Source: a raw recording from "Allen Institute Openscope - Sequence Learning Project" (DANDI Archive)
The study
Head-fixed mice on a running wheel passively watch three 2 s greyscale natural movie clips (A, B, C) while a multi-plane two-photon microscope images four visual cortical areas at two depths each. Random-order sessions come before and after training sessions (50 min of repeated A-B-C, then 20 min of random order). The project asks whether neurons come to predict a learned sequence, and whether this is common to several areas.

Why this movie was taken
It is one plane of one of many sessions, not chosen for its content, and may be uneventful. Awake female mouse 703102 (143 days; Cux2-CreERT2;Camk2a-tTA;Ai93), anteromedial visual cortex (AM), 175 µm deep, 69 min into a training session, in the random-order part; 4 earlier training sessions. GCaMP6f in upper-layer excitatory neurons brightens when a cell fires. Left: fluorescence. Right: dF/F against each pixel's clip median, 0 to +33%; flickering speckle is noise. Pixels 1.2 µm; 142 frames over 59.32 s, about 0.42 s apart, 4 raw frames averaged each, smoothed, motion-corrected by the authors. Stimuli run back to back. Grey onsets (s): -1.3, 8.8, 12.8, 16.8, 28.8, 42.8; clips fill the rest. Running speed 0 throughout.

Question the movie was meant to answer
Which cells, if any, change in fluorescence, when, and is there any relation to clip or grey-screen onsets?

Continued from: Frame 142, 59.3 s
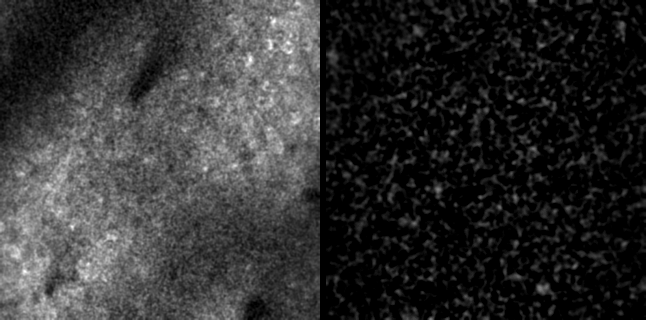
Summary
AM layer 2/3 receives clip information through V1 and other visual areas. Its excitatory neurons report spiking when calcium entry brightens GCaMP6f. The patch was quiet at 0.0 s, then fired sparsely for the whole minute, with one or a few neurons bright at a time and no population-wide burst. The firing was not random: each clip brought back its own neurons at its own delays.

During B, a right-hand neuron fired at onset (2.9, 5.0, 10.9, 15.1, 37.0, 45.0, 53.0, 56.8-57.2 s; weak in the other two). An upper-right soma often followed at about 1.2 s, and a neuron right of centre fired 1.5-2.0 s in, in all ten B presentations (4.6, 6.7, 12.6, 16.8, 32.4, 38.7, 46.7, 48.8, 54.7, 58.5 s). During A, a right-hand neuron fired at 0.1-0.5 s in six of six, then a soma left of centre at about 1 s, another at about 1.5 s and a lower-left cluster at about 1.7 s, more variably. During C, a left-edge neuron fired at 1.2-1.5 s in seven of eight complete presentations (22.3, 24.0, 34.1, 36.2, 40.0, 42.1, 52.2 s).

Diffuse fluorescence also followed the clips, rising about 3% at 0.7-1.0 s into B. The tissue stayed registered and the vessel gap did not change with these lifts, so neuropil activity, not a focus shift, is their likely source. The patch ended near silence at 59.3 s.

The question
Yes for clips, weakly for grey. The movie shows which cells changed and when, and many changes were locked to clip identity and time within the clip, far more than when clip labels were shuffled. Some neurons responded at clip onset, others mid-clip or late, so there was no common onset response. Grey recruited no consistent group: paired structures fired in the two greys that followed B (13.5-14.3 and 17.2 s) but not in those after A or C, and they also flashed once during A. The late-B neuron fired whether A, B, C or grey came next, so the following stimulus did not trigger it.

Sparse firing that recurs across repeats is known for natural images in mouse V1 [PMC7018721]. Tuning to movie content explains the locking most simply. Sequence prediction is neither shown nor excluded.

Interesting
1. The late-B neuron fired in ten of ten B presentations and at no other phase except while decaying. It may encode late B content, or anticipate C, which always followed B in training. I am confident of the locking, not of its meaning. Trace the cell through the session before training: a burst already present for B would favour content, and growth over training would favour learning.

2. The B-onset neuron also brightened at 50.9 s, when A was followed by C instead of the trained B, and at 2.5 and 56.8 s, around A-to-B switches. This hints at anticipation of B, but it stayed silent after three other A clips not followed by B, and each frame averages about 0.4 s. Confidence is low. Use unaveraged frames and all A-to-other transitions, and compare sessions before and after training.

3. The neuropil lift in B was positive in all ten presentations at 0.7 s. It could report shared input from other areas, and in V1 neuropil responses are more reliable than those of nearby cells [PMC5519560]. I am fairly confident it is clip-locked, less sure that blood-volume change plays no part. Compare the simultaneously imaged planes and areas: a delay between areas would favour neural input, and a slow signal confined to vessel-rich tissue would favour blood.

